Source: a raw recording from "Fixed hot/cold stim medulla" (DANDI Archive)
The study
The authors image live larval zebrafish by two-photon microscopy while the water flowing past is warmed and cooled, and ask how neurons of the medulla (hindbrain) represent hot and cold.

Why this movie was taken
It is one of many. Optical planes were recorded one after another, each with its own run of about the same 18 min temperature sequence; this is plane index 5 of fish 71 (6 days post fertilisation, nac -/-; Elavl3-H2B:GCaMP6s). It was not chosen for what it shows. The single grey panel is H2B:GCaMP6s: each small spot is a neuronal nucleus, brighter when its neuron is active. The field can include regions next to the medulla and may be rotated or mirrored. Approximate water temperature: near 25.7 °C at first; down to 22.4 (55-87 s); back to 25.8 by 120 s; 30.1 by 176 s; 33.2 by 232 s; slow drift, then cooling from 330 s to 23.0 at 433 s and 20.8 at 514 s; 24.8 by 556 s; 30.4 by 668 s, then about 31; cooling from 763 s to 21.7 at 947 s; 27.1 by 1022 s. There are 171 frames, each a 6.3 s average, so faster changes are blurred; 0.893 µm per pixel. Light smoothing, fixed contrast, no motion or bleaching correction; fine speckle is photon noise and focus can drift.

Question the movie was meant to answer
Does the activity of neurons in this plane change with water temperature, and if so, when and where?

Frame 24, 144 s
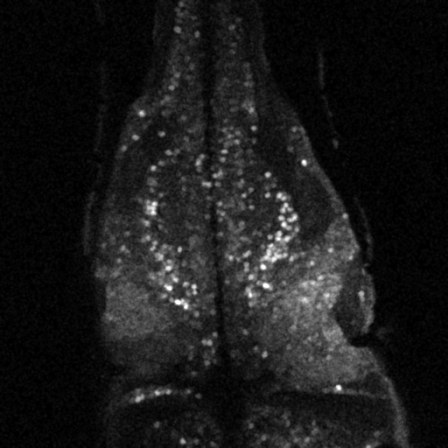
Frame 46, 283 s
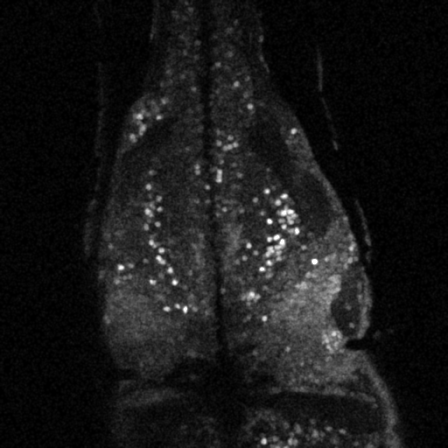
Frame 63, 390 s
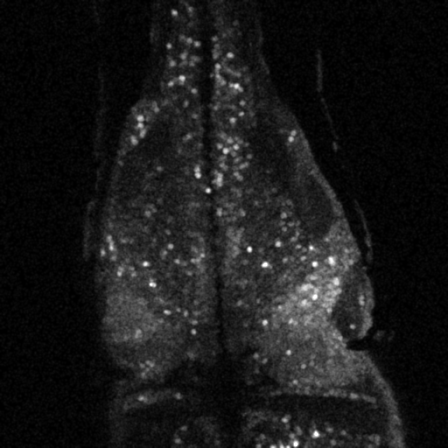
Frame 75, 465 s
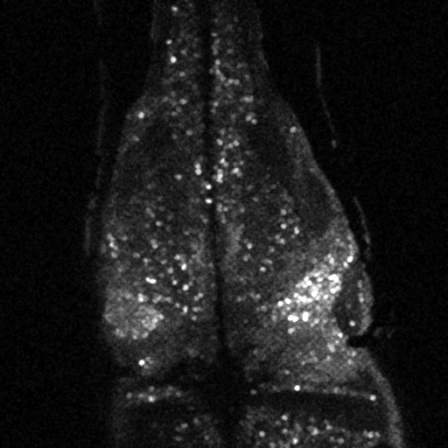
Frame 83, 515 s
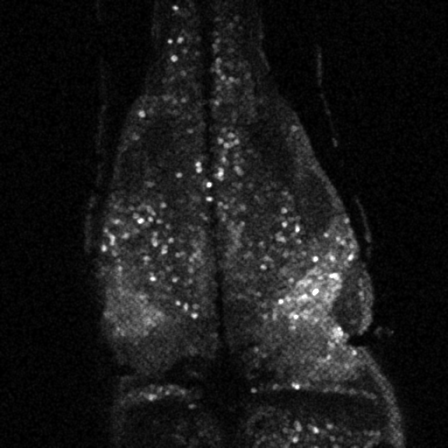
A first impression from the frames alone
The same rosette is on at a steady 25.7 °C, on in heat, off while cooling through 25.7 °C, and on again in later cold. Seen: with similar paramedian landmarks, a group of about five or six nuclei is bright at 57 s in steady water near 25.7 °C and at 270-333 s in hot water. It is almost silent at 390-427 s as the water falls through that same temperature, weak at 452-515 s in cold, and strong at 911-986 s in comparable cold. Neither a heat tuning curve nor a curve responding to both extremes gives these different values at matched temperature. Inference: falling temperature after strong heat may suppress the cells, or they may follow a slow behavioural state only loosely coupled to temperature. This goes beyond the notes' comparison at 27-28 °C because it includes a steady baseline at a similar depth.

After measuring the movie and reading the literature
Same temperature, different firing in one neuron cluster
In one recording of one zebrafish larva, all eight measured neurons of a small hindbrain cluster, active in mild, hot and cold water, nearly fell silent as the water first cooled from its hottest point, and as a group answered the cold that followed at about half the strength seen in the same cold eight minutes later; why they did so was not tested.

What could not be tested comes first: whether earlier heat caused the change. The run holds one strong and one milder heat episode, and a model with temperature history gave no gain on held-out data. These same nuclei were followed in one recording of one fish.

Beside the lateral neuropil of the notch-side medulla lies a recognisable constellation of eight nuclei. The first reader saw correctly. The mean signal is 0.54 in the starting water near 25.7 °C, 0.72 in the heat, 0.13 at 402-427 s as water falls through about 25 °C, 0.34 in the first long cold and 0.68 in the late cold. All eight nuclei follow the dip, and all eight are weaker in the first long cold than in the late cold. The constellation stays recognisable while dim.

Focus is the main danger. In warming phases the tissue moves by about one optical plane. A depth index computed without the rosette keeps every frame of both colds at strict tolerance, and their values do not overlap: 0.25-0.41 and 0.61-0.76. The dip is less clean: 3 of 10 frames pass, at 0.19-0.23, still far below the start. A neighbouring cold-responsive cluster is equal in the two colds (0.276 and 0.263), so the preparation did not simply dim. Averaging, fixed contrast and excerpting could not produce this difference.

The comparison at 25.7 °C is the weaker part. A 20 s lag puts much of the silence at 26-29 °C, where the second descent is also low, and improves one curve more than history does. The start is not fully steady either. The halved cold response survives every lag from 0 to 30 s. Cooling itself does not silence the cells, for they stay bright in two other ramps.

The best account is a hot arm and a cold arm with a trough between, and a cold arm that was temporarily weak after the first descent. Thermal history and an unrecorded internal state are about equally likely causes. The neighbouring planes, with other nuclei and other runs, give mixed support: plane 6 leans the same way in cold (5 of 13 higher late, none lower) but its start is not above its dip, and plane 3 hardly differs (3 of 14 against 1). On the left, 11 of 18 agree and 3 oppose. No full repeat was found in five movies.

The record gives no results and I found no paper. The nearest work opened is on worm AFD neurons, whose warming response depends on past temperature. The decisive test is the same cold after strong, mild or no heat, with depth correction and tail recording.

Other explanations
1) Slow internal or behavioural state, about 35%. For: other planes, recorded in other runs, repeat only parts; abrupt rise at 885 s; no tail record. Against: plane 6 leans the same way. A crude check, frame-to-frame image shift, is uncorrelated with the trace (-0.02), though shift is larger in late than early cold (0.43 against 0.23), so movement is not excluded.

2) One U-shaped curve plus lag, about 10-15% as the whole account. For: a 20 s lag raises cross-validated fit from 0.09 to 0.27, better than any history model, and explains much of the 390-408 s silence, since the second descent at lagged 26.3-28 °C is also low (0.28). Against: the halved cold response at every lag.

3) Focus drift, about 10% for the cold contrast, more for the deepest part of the dip (depth -0.018, against 0.002 at start). Against: the constellation persists.

4) Cooling itself suppresses, about 5%: contradicted by two bright cooling ramps.

5) The start is a residual response to an earlier cooling or to scan onset: untested; the preceding run was not opened.

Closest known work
Nearest opened: PMC9725164 (passages). C. elegans AFD responds to warming depending on past cultivation temperature. Same: past temperature shifts a thermal response. Differs: one primary sensory neuron in a worm, hours of cultivation. Left as new: a candidate, minutes-long lowering of the cold response in vertebrate hindbrain cells that also respond to heat.

PMC4843090 (passages opened): insect cold receptors and central cold-warm projection neurons. Same: central cells taking both signals. Differs: insects; no cold response lowered after heat in the passages read.

PMC8456632 (passages opened): water temperature changes zebrafish exploration; brain states mentioned. No medulla thermal imaging in the passages read.

PMC6936144 (passages opened): eye-position cells in hindbrain, a possible identity; no temperature in the passages read.

From memory only, not opened: zebrafish heat-circuit papers by Haesemeyer and colleagues, cited within PMC8456632.

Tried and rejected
Bleaching or global dimming: rejected; cells recover, and over the whole plane changes go both ways (52 of 241 nuclei higher in late cold, 40 higher in early). Display: contrast is fixed; saturated rosette pixels are under 1% in all epochs, and clipping would shrink the contrast, not make it. Averaging: 15-frame (6.3 s) averages blur bursts but cannot make an epoch-long halving. No motion correction in the file: registered by me; z motion cannot be corrected, so frames were gated instead. Excerpting: nearly the whole run, so not selective. Rate of temperature change: did not help. History model: no cross-validated gain. Plane 3 as a readout of the same nuclei: brightness not comparable (0.31-0.53). Rewarming 556-640 s: no depth-matched frame, no conclusion. Left side not clean: 11 of 18 band nuclei higher in late cold, but 3 lower. First run of a check failed on syntax; repeated as a check.

